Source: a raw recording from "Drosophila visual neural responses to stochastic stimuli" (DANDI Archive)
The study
The authors image neurons of the motion-detection circuit in the optic lobe of living fruit flies by two-photon microscopy during visual stimulation. They alter ion channel expression in single cell types to ask how the timing of excitatory and inhibitory inputs to the direction-selective T4 and T5 cells affects speed tuning.

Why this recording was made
It is one of many in the collection, from a female control fly with no manipulation listed (Mi1_GC6f). Mi1 neurons, excitatory medulla inputs to T4, express GCaMP6f, which brightens as calcium rises (930 nm excitation). One fluorescence panel. The excerpt is raw frames 6517-7296 of 11577, 4 averaged per frame: 195 frames, 0 to 59.69 s, about 0.31 s apart, using the stated 13 Hz rate (the series header says 3 Hz, taken to be an error). Averaging hides faster changes. Smoothing is 1 px, contrast is fixed, and the picture is enlarged 2x. Stored frames appear already motion-corrected, so jumps or black margins may occur; bleaching is uncorrected. Scale is unknown and the picture may be rotated or mirrored. The stimulus during the clip is not stored; horizontal stripes or uniform flicker are probably stray stimulus light. The clip was not chosen for its content and may be uneventful. No label identifies the structures in the frames.

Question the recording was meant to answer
How does calcium in control Mi1 neurons vary over time during visual stimulation, for comparison with Mi1 neurons with altered channel expression?

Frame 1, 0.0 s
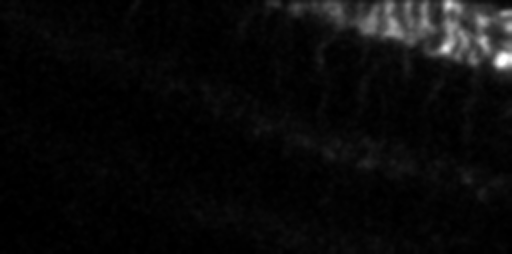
Mi1 neurons repeat once per column across the fly's medulla, each sending a neurite through the layers with arbors at about M1, M5 and M9-10. From other work, the photoreceptor-driven lamina cell L1 releases glutamate, which inhibits Mi1 through the chloride channel GluClα, although GABA also helps make Mi1 respond to light increases (PMC6845231). When light increases, L1 hyperpolarizes and releases less, which helps Mi1 depolarize; calcium enters, and Mi1 excites T4 dendrites in M10, probably with acetylcholine (PMC5435463). T4 compares this input with others that differ in timing, so ion channels that shape Mi1's response could shift T4's speed tuning. This control fly supplies the normal calcium time course.

In this frame the Mi1 population carries most of its GCaMP6f signal in one band of neuropil, split into strips and knots that fit arbors of neighbouring columns. Faint, thin processes run from its edge toward a much dimmer parallel band, as neurites linking layers would. These may be successive Mi1 arbor layers, but which ones is uncertain, and the dim band could be weak expression in another neuropil.

The brightest knot, at the band's edge, may hold more calcium, or simply more indicator or thicker membrane in focus. A single frame cannot separate resting calcium from a response, so this is only the starting level.

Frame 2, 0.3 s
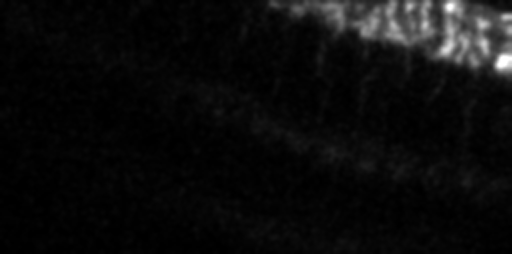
The Mi1 neurons' main arbors brighten by about a fifth over this third of a second, across neighbouring columns, while keeping almost the same pattern of strips and knots. The dim parallel band gains less and only along part of its length. Calcium entering many columns after a light increase could do this, and GCaMP6f is fast enough to report it.

However, the band and its knots are also displaced slightly together, and some thin neurites come into view while others fade. That fits the brain moving a little relative to the focal plane, as it does in a living fly. Because the gain is uneven between bands and rests on two frames, calcium and movement cannot be separated here. The stimulus is unknown, so even a real rise could not yet be called a visual response.

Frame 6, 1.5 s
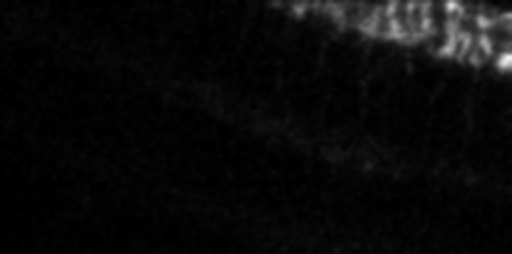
The Mi1 neurons lose signal together, ending about a fifth dimmer than they were at 0.3 s. Their arbors fall about a tenth by 0.6 s, hold that level, then fall again in the last frame, with nearly the same columnar pattern throughout. The dim parallel band also weakens, by roughly 15 to 30 percent, so the loss is not confined to one layer.

A shared fall fits declining calcium: when light dims, L1 should release more glutamate, inhibiting Mi1 and reducing calcium entry, and GCaMP6f can lose signal over a few hundred milliseconds. The brightest knot loses somewhat more and the thin neurites look different again, so a small change of focus may add to it. A calcium change would be more convincing if the same arbors rose and fell repeatedly without changing shape.

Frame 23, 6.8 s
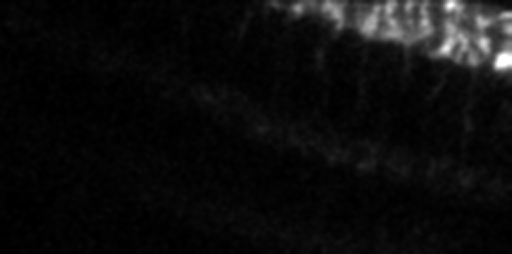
The Mi1 neurons pass through a low stretch and then make a shared rise that lasts. Their signal stays low through about 4.9 s. It steps up by about a fifth within one frame at 5.2 s, in the main arbors and the dim parallel band alike, and remains above the earlier level through 6.8 s, when it is highest. A light increase could do this by relieving Mi1 of L1's glutamatergic inhibition, and the step is within GCaMP6f's speed.

Movement still contributes. Between about 1.8 and 4.3 s the arbors soften and their outlines depart from the usual pattern while the brightest knot fades strongly, so part of the recovery is tissue returning to focus. The thin neurites fade and return in about the same places, so they are probably fixed processes. But the rise is shared by two bands and spans about a second and a half, so movement is not its only plausible cause.

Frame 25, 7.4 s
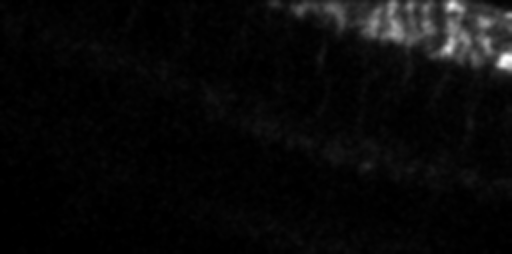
The Mi1 neurons do not hold the higher signal seen at 6.8 s. Over about 0.6 s their arbors dim by about a quarter in neighbouring columns, and the dim parallel band falls by about a third. If the earlier brightening was calcium entry, this would be its decay: Mi1 would lose depolarizing drive, or receive more glutamate from L1, and clear calcium by pumping and buffering. GCaMP6f loses signal over a few hundred milliseconds, so the speed fits.

A fall across both bands favours a brief calcium change but does not establish one. The brightest knot shifts and looks smaller at the edge of the view, the gaps between some strips change, and the thin neurites fade or reappear unequally, so part of the loss is probably tissue moving through focus. With the stimulus unknown, this transient cannot be called a visual response; similar rises and falls recurring in the same arbors would strengthen that reading.

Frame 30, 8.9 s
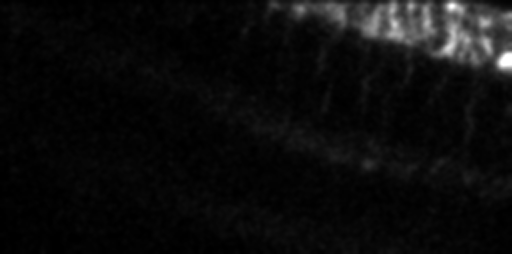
The Mi1 neurons regain most of the signal they lost, together, in about 0.6 s. By 8.0 s their arbors are about a fifth brighter than at 7.4 s in neighbouring columns, and they stay up through 8.9 s with nearly the same strips and knots. The brightest knot recovers with them, and the dim parallel band keeps gaining to 8.9 s, when it is about half again as bright as at 7.4 s.

A shared recovery across columns and bands, with little change in outline, fits calcium re-entering Mi1 as L1's glutamate release falls. It strengthens the case that the earlier dip included a shared calcium decay. Several neurites become clearer over the same period, though not all together, so a small change of focus probably adds to the gain. The knot is near the display's ceiling, which hides its exact time course.

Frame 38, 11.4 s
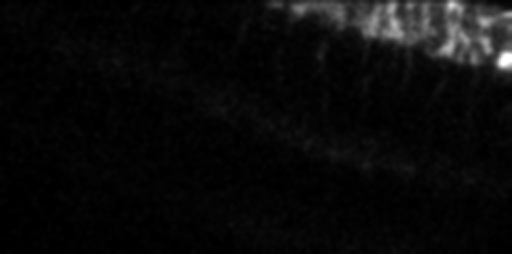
The Mi1 neurons rise once more, hold a high signal for about a second and a half, then fall together. Their arbors gain about a seventh by 9.2 s and stay near that level through about 10.5 s. They then decline in small steps, reaching by 11.4 s about four fifths of their 9.8 s level. Their strips and knots keep nearly the same outlines throughout.

The fainter bands follow the same course with larger fractional changes: the dim parallel band loses about a third from 9.8 to 11.4 s, and begins falling slightly earlier. The long neurite beneath the brightest knots fades too. A light decrease, raising L1's glutamate release onto Mi1, could lower calcium in all of these at once, and the speed suits GCaMP6f. Drift out of focus could add to the neurite's fading, because thin processes leave the focal plane first, but it explains less well why dense arbors in several bands dim together without being redrawn.

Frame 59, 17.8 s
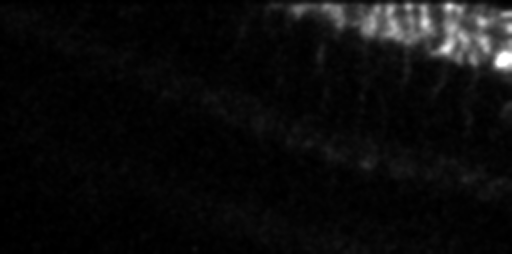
The Mi1 neurons reach two low points and then recover sharply. Their arbors are dim around 13.5 s, regain part of their signal by 14.2 s, and fall to a second low at 15.4 s. They then brighten by about half within a second, by 16.3 s, and end still brighter at 17.8 s. The dim parallel band follows, rising by about two thirds over the same second, and the brightest knot falls and returns with the arbors.

Calcium rising in many columns as L1's glutamate release falls would fit both the speed and the sharing between bands. However, the arbors beside the knot change outline between 15.4 and 16.3 s, strips become crisper, the thin neurites return in nearly the same places, and a rounded process becomes visible beneath the knot. The recovery therefore probably combines tissue returning to focus with calcium entry.

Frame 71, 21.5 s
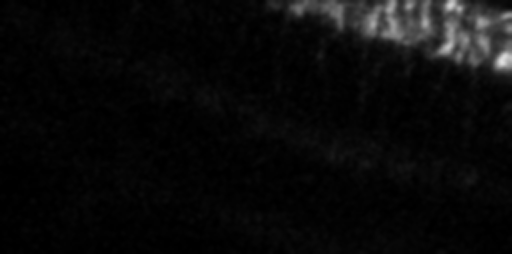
The Mi1 neurons climb to a high signal and then lose it quickly. Their arbors brighten further around 18.8 s and stay high through 20.0 s. They drop by about a sixth within 0.6 s, and by 21.5 s are about a quarter dimmer than at 20.0 s. The dim parallel band rises and falls with them, losing roughly 25 to 40 percent, and the third, still fainter band is easiest to see while all bands are bright.

This plateau and fall, shared across bands and columns with little change in the arbors' strips, fit calcium that stays raised for over a second and then decays, as would happen if light dimmed and L1 released more glutamate onto Mi1. The thin neurites lose more than the arbors and the brightest knot drops below the display's ceiling, so some focal drift is possible. Three parallel bands would fit Mi1's arbors at M1, M5 and M9-10, but their identity remains uncertain.

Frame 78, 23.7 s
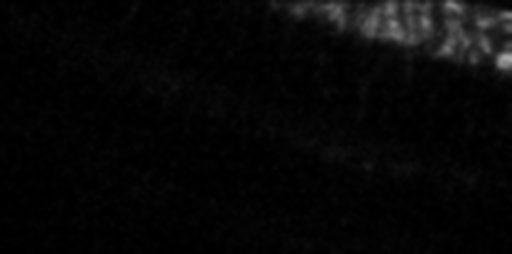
The Mi1 neurons briefly regain a little signal, then lose it in steps to their lowest level so far. Their arbors are about a tenth brighter at 21.8 s, drop by about a fifth by 22.8 s, and fall again by about a quarter from 23.1 to 23.7 s. The dim parallel band fades at both steps. The brightest knot stays bright through 23.1 s and is then smaller and well below the display's ceiling.

This speed would suit calcium clearance and GCaMP6f's decay if light dimmed and L1 released more glutamate onto Mi1, and the first step is shared across columns. The second is uneven: columns nearest the knot lose about 40 percent, those further along only about a tenth. Columns viewing different parts of a stimulus could differ this way, but so could tissue tilting through focus, and the brain had also shifted slightly by 22.8 s. A shared calcium fall, with a local loss of focus added at the end, is therefore plausible.

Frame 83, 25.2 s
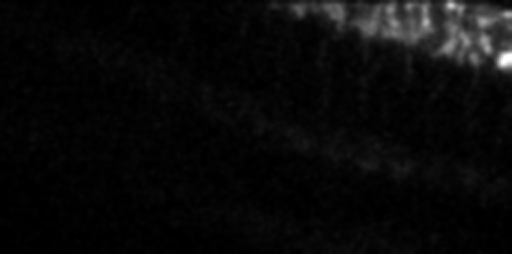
The Mi1 neurons go through an uneven dip and recovery in signal, with movement and a possible shared calcium change mixed together. The arbors nearest the brightest knot regain signal by 24.0 s, then dim and lose sharpness by 24.6 s. At 25.2 s the knot jumps back to the display's ceiling within one frame, while arbors beside it gain about a third and those further along less.

GCaMP6f can brighten this fast, so calcium entry after a light increase, with less glutamate from L1, could contribute to the shared gain, which also reaches the dim parallel band. The knot's larger jump fits less well: if it is a thick process or cell body, its small surface for its volume should make its calcium change more slowly than that of fine arbors. Different neurites also stand out at 24.0 and 24.9 s, and the arbors' outlines differ more than usual from one frame to the next. The knot and neurites are therefore probably re-entering focus.

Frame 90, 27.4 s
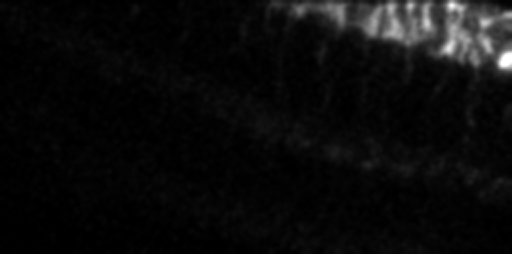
The Mi1 neurons make a brief, shared fall and recovery, then end with a second shared gain. Their arbors lose over a quarter of their signal between 25.5 and 26.2 s and regain it within one frame, by 26.5 s. After a smaller dip at 26.8 s they brighten by about a third to 27.4 s, their highest in this interval. The brightest knot follows the same course.

The dim parallel band and the faint third band change at the same moments, by somewhat larger fractions, and the main arbors keep nearly the same strips. If light dimmed and then increased, a rise and fall in L1's glutamate release could move calcium in many columns and in several arbor layers this fast. The unchanged outlines make defocus an unlikely sole cause. Different stretches of the long neurite beneath the knot do become clear at different times, as a winding process would when crossing the focal plane, so small movement continues alongside.

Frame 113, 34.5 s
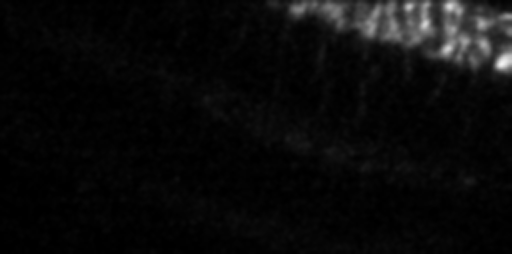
The Mi1 neurons keep a comparatively steady signal, within roughly ten percent for most of about five seconds, after a shared gain of about a fifth between 28.0 and 29.2 s. Their arbors change little through 33.2 s and are about 15 percent weaker by 34.5 s. The dim parallel band peaks near 29.2 s and then declines slightly while the main arbors do not.

The brightest knot separates from its neighbours: it leaves the display's ceiling after about 31 s and is clearly dimmer from 32.6 to 33.2 s while the arbors hold. The long neurite beneath it fades unevenly, and another farther along the band becomes clearer. Calcium loss or bleaching across the cells should not do this, so the knot is probably leaving the focal plane as the tissue tilts or drifts slightly.

The steadiness need not mean the cells are idle. If light fluctuated quickly, L1's glutamate release and Mi1's calcium could rise and fall within each averaged frame, leaving only a nearly constant mean.

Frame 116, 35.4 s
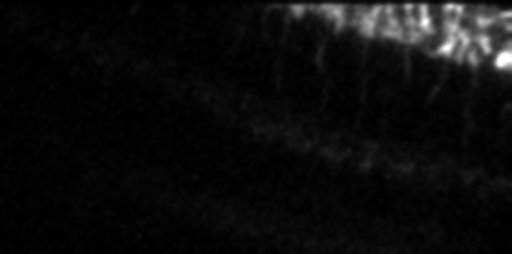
The Mi1 neurons dip further at 34.8 s and then brighten together by about 45 percent in 0.6 s, one of the clearest shared rises so far. The gain spreads through neighbouring columns and reaches the dim parallel band, which rises by half or more, and the faint third band, which nearly doubles. The brightest knot returns to the display's ceiling, and several neurites, including the long one beneath it, reappear in their old places.

The arbors keep closely matching outlines from the low point to the peak. Tissue returning to focus should redraw them, so a rise in calcium is the better reading: a light increase that lowered L1's glutamate release could raise it in several arbor layers this fast. The brain does shift slightly at the same time, so altered focus or light collection may add to the gain. The quick recovery also shows that the earlier dimming was reversible, so bleaching contributed little to it.

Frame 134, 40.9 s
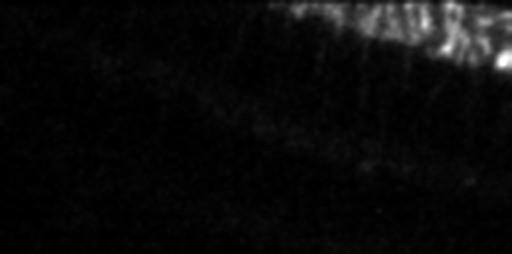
The Mi1 neurons stay bright for most of this interval, with a clear shared dip in the middle and a fall at the end. Their arbors lose about a fifth between 37.5 and 38.2 s, stay low at 38.5 s, then recover within one frame at 38.8 s. The dim parallel band loses about a third and returns at the same moments. The arbors keep the same strips before, during and after, so this brief dip fits calcium falling and rising across columns and layers better than tissue moving in and out of focus. A short light decrease, with a pulse of glutamate from L1, could cause it.

By 40.9 s the arbors are again about 15 percent dimmer within 0.6 s, still with preserved outlines, and the dim parallel band loses roughly 30 percent. The slanted neurite and the long one beneath the brightest knot fade almost from view and the knot shrinks, so a small change of focus may contribute, but the shared loss without redrawn arbors allows for a real calcium fall.

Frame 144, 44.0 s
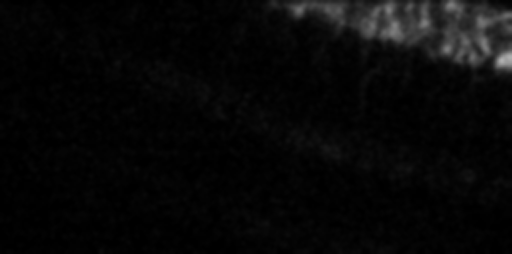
The Mi1 neurons lose signal in two stages, through a mixture of tissue movement and probably falling calcium. Their arbors recover slightly by 41.8 s, lose about a fifth by 42.5 s, and partly recover. From 43.4 to 44.0 s they lose another quarter across neighbouring columns, while the brightest knot drops well below the display's ceiling.

The dim parallel band falls at the end too, by about 20 to 30 percent, as does the faint third band. A light decrease, with more L1 glutamate and less calcium entry, could lower calcium throughout the cells this fast. But here the outlines also change: arbors beside the knot blur, and a curved neurite farther along becomes clearer while those near the knot nearly vanish. Movement therefore contributes more than in dips that left the arbors' outlines intact.

One strip tip near the knot fades over the whole interval. Calcium falling in a single column is possible, but slow drift could do the same.

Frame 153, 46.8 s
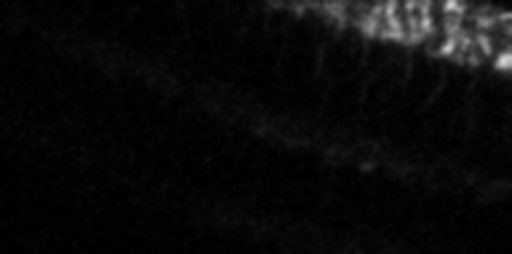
The Mi1 neurons remain dim through 44.9 s and then regain signal over about two seconds, with movement and possibly calcium both involved. Their arbors brighten in steps, ending about a third above the level at 44.0 s. The gain is uneven: columns farther from the brightest knot recover first, while those beside the knot lag and change outline. The knot itself partly recovers, weakens to its lowest at 45.8 s, then gains again, so the tissue near it is probably tilting through focus.

The dim parallel band brightens by about half over the same period and the third band also gains, which falling L1 glutamate release and calcium entry across layers could explain. Within the dim band, one small spot stands out from 45.5 s, as a single terminal or bouton entering focus would. The strip tip that had faded brightens again by 46.2 s, so its fading was reversible. By 46.8 s several neurites leave the band at fairly regular intervals, as one process per column would.

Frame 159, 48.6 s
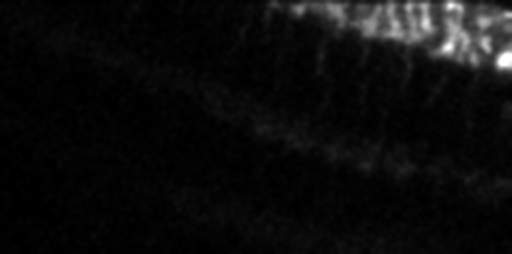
The Mi1 neurons brighten by about a fifth within one frame at 47.1 s, dip by about 15 percent at 47.7 s, and recover by 48.6 s. Their columnar arbors keep nearly the same strips, and neighbouring columns take part together. The brightest knot regains the display's ceiling at 47.1 s along with its neighbours, by a larger fraction, so calcium or focus could both contribute to its return.

The dim parallel band dips and recovers with the main arbors, by about a quarter down and then roughly half up. Changes in L1's glutamate release could shift calcium in both layers at this speed. Small movement continues: the bright spot in the dim band fades within one frame, and one neurite strengthens at 48.0 s as the slanted one beside it weakens and then returns in the same place. Those details fit processes crossing the focal plane, whereas the common rise and fall is harder to assign to focus alone.

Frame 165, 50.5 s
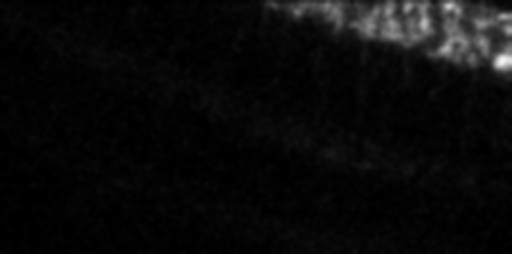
The Mi1 neurons rise to a bright plateau for about a second and then drop together. Their arbors gain about a sixth at 49.2 s and stay high through 50.2 s, while the dim parallel band rises by about a third and the faint third band becomes easier to see. The long neurite beneath the brightest knot is clearest early in this plateau. At 50.5 s the arbors lose about a quarter and the dim band over a third within one frame.

A light increase followed by a decrease, lowering and then raising L1's glutamate release, could produce this rise and fall in calcium across columns and layers, and GCaMP6f is fast enough for most of it. One strip tip beside the knot gives way to a rounded loop at 50.5 s and some neurites nearly vanish, so the tissue probably moves a little too. But the arbors farther from the knot dim by the same fraction with their strips unchanged, so loss of focus is unlikely to explain the whole drop.

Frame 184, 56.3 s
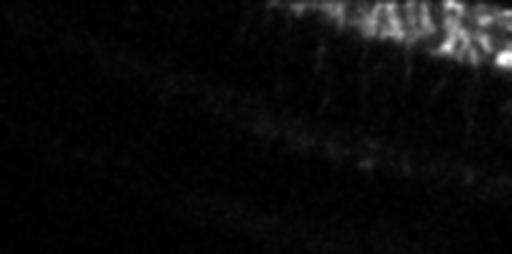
The Mi1 neurons stay dim for several seconds after the drop at 50.5 s, then recover by 56.3 s. By 50.8 to 51.4 s the rounded loop beside the brightest knot has reopened into strips and the knot is back at the display's ceiling, yet the arbors remain about a quarter below their level at 50.2 s, and the dim parallel band about a third below. Focus had returned but the signal had not, so lower calcium is a better explanation of that drop than movement.

Around 53.5 s movement does dominate: columns nearest the knot dim and blur while those farther along do not, and a short neurite stays visible as the slanted one vanishes. The signal recovers briefly, falls again to a low at 55.1 s, then rises by about 45 percent in 0.6 s in the arbors and the dim band alike. A light increase that lowered L1's glutamate release could raise calcium in both layers this fast, although outlines also change somewhat, so focus may add to it.

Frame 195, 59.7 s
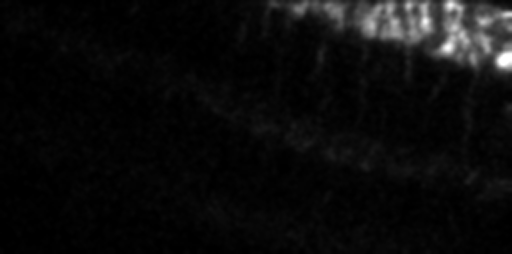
The Mi1 neurons brighten a little further by 56.6 s and then fluctuate together around that higher level until the clip ends. Their arbors keep the same strips, weaken by about a tenth near 58.2 s, peak at 59.1 s, and slip slightly by 59.7 s. The brightest knot stays near the display's ceiling for much of this time, where calcium changes in it would be hidden.

The dim parallel band rises to 59.1 s and weakens by 59.7 s in step with the arbors. Its small spot fades and the long neurite beneath the knot comes and goes in the same place, so slight movement through focus continues.

Over this minute, columns and parallel bands repeatedly rose and fell together, often with the arbors' outlines unchanged. Shared changes in Mi1 calcium, perhaps following light through L1, probably contribute much of this, with movement added at particular moments. A change in how much light reaches the detector could also be shared, so proof would need stimulus timing, unaveraged frames and a calcium-insensitive marker.

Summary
Mi1 neurons repeat once per medulla column. From other work, a light increase reduces L1's inhibitory glutamate release; with help from GABAergic inhibition, Mi1 responds with calcium entry (PMC6845231) and excites T4. Ion channels that shape this response could therefore influence T4's speed tuning.

Here, GCaMP6f shows the arbors of neighbouring columns as one bright band, with thin neurites running toward a dim parallel band and on toward a fainter third one, probably successive Mi1 layers. All three bands rise and fall together over seconds. The main arbors spend most of the minute between about 0.7 and 1.25 times their usual level, with low points near 13.5-15.4, 23.7-24.6, 44.0-44.9 and 55.1 s and high stretches near 9.2-10.5, 18.8-20.0, 35.4-37.5 and 49.2-50.2 s. Many steps leave the outlines unchanged, such as the dip at 26.2 s, the rise at 35.4 s and the dip at 38.2 s. After the drop at 50.5 s, focus returned but the signal stayed low. Shared calcium changes are therefore likely, although altered light collection cannot be excluded. Movement clearly adds to some changes, for instance around 1.8-4.3, 43.4-45.8 and 53.5 s. Signal at the end is not below the start, so there is little net loss from bleaching.

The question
The movie answers this in part. Averaged over about 0.3 s, control Mi1 signal is not flat: it swings together across columns and bands, with steps of a fifth to a half within one second and plateaus lasting one to several seconds. Signal is steadiest around 30-33 s. The clearest examples are 25.5-26.5, 34.8-35.4, 37.5-38.8 and 49.2-50.8 s. Sharing across columns would fit a stimulus covering many columns, or a change in the fly's state, better than independent light at each column. Faster responses could be hidden by averaging, and the knot's calcium by the display's ceiling. Without stimulus timing, response timing and the comparison with altered channels cannot be judged.

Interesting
1. The parallel bands differ greatly in signal, by over tenfold between the brightest and the next, yet change together, and the fainter ones change by larger fractions. The difference could reflect indicator amount, membrane density or resting calcium. I am sure of the pattern, not its cause. A calcium-insensitive co-label and layer markers would test it.

2. The brightest knot lies on the band's side facing the dim band. Mi1 cell bodies normally lie outside the medulla layers, so if these bands are Mi1 layers, it is probably not a normally placed soma. It also fades separately from its neighbours near 32.6 and 45.8 s, as a structure crossing the focal plane would. My confidence is low to moderate; a z-stack or single-cell labelling would show which.

3. The shared swings last seconds, longer than GCaMP6f's own decay. Slow light changes, behavioural state or brain movement could drive them. Brain motion and moving overlying tissue can alter the fluorescence collected (PMC12214772), so movement and calcium may be confused. Filming the fly while imaging with a reference fluorophore could separate them.

